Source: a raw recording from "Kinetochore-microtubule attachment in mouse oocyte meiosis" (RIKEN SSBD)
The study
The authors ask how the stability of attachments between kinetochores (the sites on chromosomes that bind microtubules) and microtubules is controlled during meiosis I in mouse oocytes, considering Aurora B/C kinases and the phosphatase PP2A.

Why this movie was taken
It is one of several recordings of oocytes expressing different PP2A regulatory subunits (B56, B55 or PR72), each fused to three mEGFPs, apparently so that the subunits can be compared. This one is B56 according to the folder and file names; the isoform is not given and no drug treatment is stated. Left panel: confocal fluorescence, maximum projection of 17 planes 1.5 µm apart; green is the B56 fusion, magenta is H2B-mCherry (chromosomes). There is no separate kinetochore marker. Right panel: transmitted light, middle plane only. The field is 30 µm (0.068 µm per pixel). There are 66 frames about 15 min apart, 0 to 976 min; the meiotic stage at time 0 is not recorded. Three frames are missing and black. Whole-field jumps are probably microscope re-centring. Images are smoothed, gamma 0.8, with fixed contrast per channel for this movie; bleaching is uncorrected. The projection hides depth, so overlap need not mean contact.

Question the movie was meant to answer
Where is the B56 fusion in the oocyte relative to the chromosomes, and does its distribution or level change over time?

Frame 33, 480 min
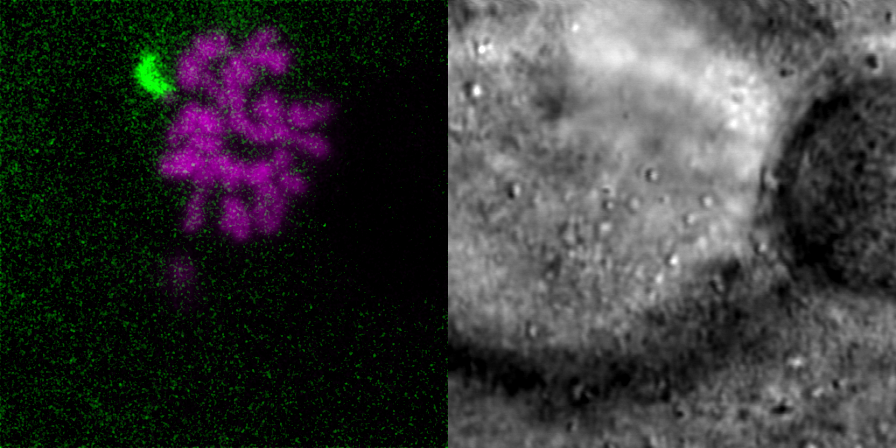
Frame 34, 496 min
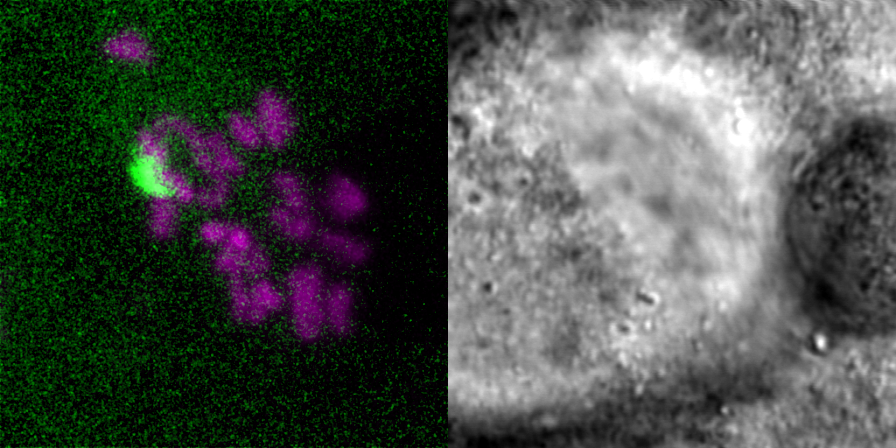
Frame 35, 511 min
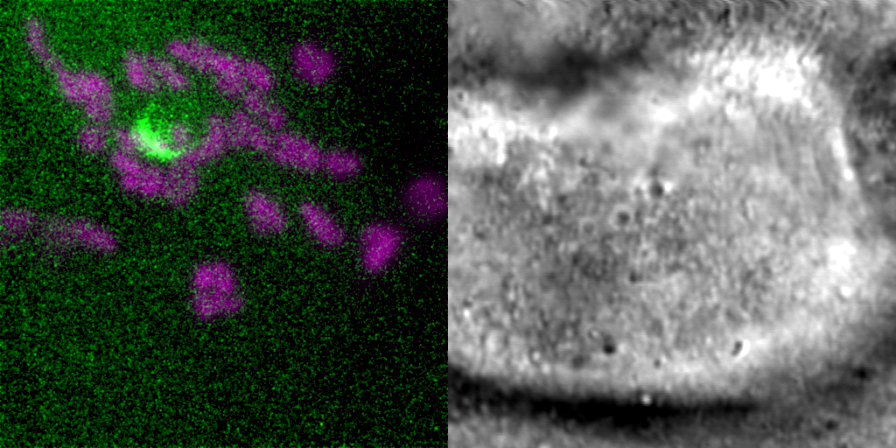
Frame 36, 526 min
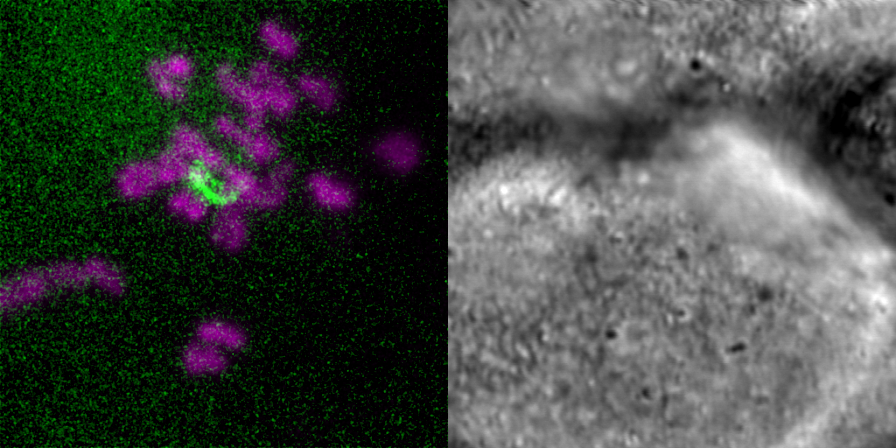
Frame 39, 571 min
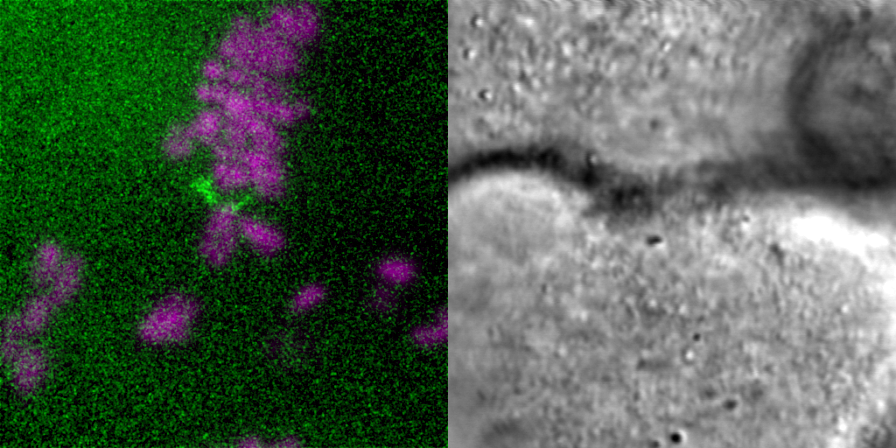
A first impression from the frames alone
B56 fusion builds one transient bright structure after anaphase I, away from kinetochores. Seen: a faint spot at 450 min becomes a curved streak at 465 min and a bright crescent about 3 µm long at 480 min, brightening while the illumination falls. It carries no H2B, settles at the cleft by about 526-571 min and is gone from view by 736 min. This is the only strong B56 concentration in the movie. Established: in dividing cells PP2A-B56 is reported to shift to central-spindle proteins such as KIF4A after anaphase. Inference: a midbody or spindle remnant in an oocyte, which the background does not mention, although two other B56 oocytes of the series were noted to form a similar bar. A vesicle or fusion-protein aggregate remains possible.

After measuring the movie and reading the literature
B56 fusion gathers at mouse oocyte division site
In three of four mouse oocytes examined (the fourth could not be scored), a fluorescent version of the phosphatase subunit B56 gathers after the first meiotic division in a bar or cup up to about 5 micrometres long at the border of egg and polar body, probably the midbody, although no midbody marker was imaged.

The decisive tests are missing: no midbody or tubulin marker, no GFP-alone oocyte, no z-stack. What follows rests on place, time and shape.

When a mouse oocyte finishes meiosis I it pinches off a polar body, and the last bridge between the cells is the midbody. Here chromosomes separate at frame 28 (405 min). From frame 31 one green object appears, reaching 0.72 in linearised local contrast at frame 33 against 0.09-0.12 before. It is 1.7 um long at first and 3-4 um at frames 33-37: a filled crescent, then a thin cup convex toward the polar body, over the dark cleft in xy. The structure is real.

Two parts of the first reading fail. It is not shown to vanish: it is 4.5 um from the lower edge at frame 48 and crosses it at 49. Its growth is not secure, since the replicate's signal flickers threefold between frames, possibly from leaving the 24 um stack. From frame 41 it also lies within 2 um, in projection, of one chromosome pair. Projection could produce that overlap and alter the cup, but not the bright object.

A bar or arc occurs in 3 of 4 B56 oocytes; the fourth, L2, has most telophase frames missing. L6 has a bar nearly 5 um long between egg and polar-body chromosomes, preceded by bright puncta one frame after metaphase. L20 has a bar at the boundary that ends outside the egg rim. Early midzone signal is bright only in L6, faint in L20 and undetected at frame 28 here. No usable negative control exists: B55 L9 has a faint spot and its division site mostly out of view, and PR72 L11 never divides.

The best reading is the midbody (about 85%, inferred). The cup resembles the oocyte midbody cap carrying MKLP1 and RACGAP1, but only in 1 of 3 oocytes, so the cap is about 35%. A route exists but is untested: human B56-family subunits bind phosphorylated RACGAP1, and KIF4A is an anaphase partner. Worm oocytes show B56 on the anaphase I central spindle. Passive trapping of an overexpressed fusion is not excluded.

The source abstract concerns kinetochores; the full paper and Figure S3A could not be read. What remains new is a B56 fusion at the mouse oocyte division site in three oocytes, expected from mitosis and worms. Next: 3mEGFP alone, MKLP1 or RACGAP1 with tubulin, an LxxIxE-pocket mutant, and endogenous staining.

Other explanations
1. Overexpressed 3mEGFP fusion passively trapped in the dense midbody (about 25% as the reason for the signal; it shares the midbody location). For: no mEGFP-alone control; B55 L9 has a faint spot on the cell's outer side at frames 36, 38, 41-42, so B56 specificity is not shown. Against: no comparably bright bar in B55, a weak argument given its field of view; ordered puncta in L6.
2. Aggregate or vesicle unrelated to division (about 7%). For: no marker, flicker, bright compact shape. Against: 3 of 3 scoreable oocytes, all after anaphase, one object each, at the division site.
3. Autofluorescent debris or bleed-through (about 3%). Against: red is at background when isolated; absent before anaphase.
4. Kinetochore or centromere signal on a chromosome in the bridge or polar body (about 5%). For: 0.6-1.8 um from one chromosome pair from frame 41. Against: up to 8.4 um from visible H2B at first; continuous arc.
5. Projection or display artefact. Max projection cannot create a bright object from dim ones, but it can create the apparent overlap with chromosomes, alter the apparent cup shape, and hide depth; stack limits can create apparent growth and fading.

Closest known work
NEAREST: PMC5586252 (opened): B'(B56)-family subunits bind phosphorylated RACGAP1/Cyk4, a midbody centralspindlin protein, and regulate Ect2 binding in human cells; it cites PP2A-B' control of midzone length via KIF4A. Same protein family and site; mitosis, not oocytes.
PMC10654508 (opened): mouse oocyte meiotic midbody with an MKLP1/RACGAP1 cap bulging toward the polar body and a remnant. Same place, timing and (1 of 3) shape; my phosphatase, PP2A and B56 search terms gave no B56 localisation.
PMC7787666 (opened): C. elegans oocytes, B56 subunits on the central spindle in anaphase I through BUB-1; the PP2A scaffold signal disappears by late anaphase. Closest meiotic precedent; no midbody cup in the passages read.
PMC12357305 (opened): review, PP2A-B56 redirected to KIF4A at the anaphase central spindle.
PMC7072534 (opened): mouse oocyte B56 review; no midbody, midzone or telophase passage returned.
PMC13689505 (opened): midbody remnant review; no B56 passage returned.
PMC10979585 (abstract only): KIFC3 on mouse oocyte midbody.
LEFT AS NEW: a B56 fusion at the mouse oocyte egg/polar-body division site, persisting for hours, in 3 oocytes.

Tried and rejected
First-pass spot detection hit border artefacts in most frames, so borders were excluded. The H2B-masked detection missed main frames 36-37, so hand-placed positions were used for shapes. Bar-to-cytoplasm ratios were not used, because the black level is clipped and contrast is set per movie. B55 versus B56 level comparison was rejected for the same reason and because B55's division plane is mostly out of view. PR72 L11 as negative control was rejected: still in metaphase at its end. Rise and decay kinetics were rejected because of stack and field exit. The central-spindle-first sequence was demoted: bright in 1 of 3 oocytes only.

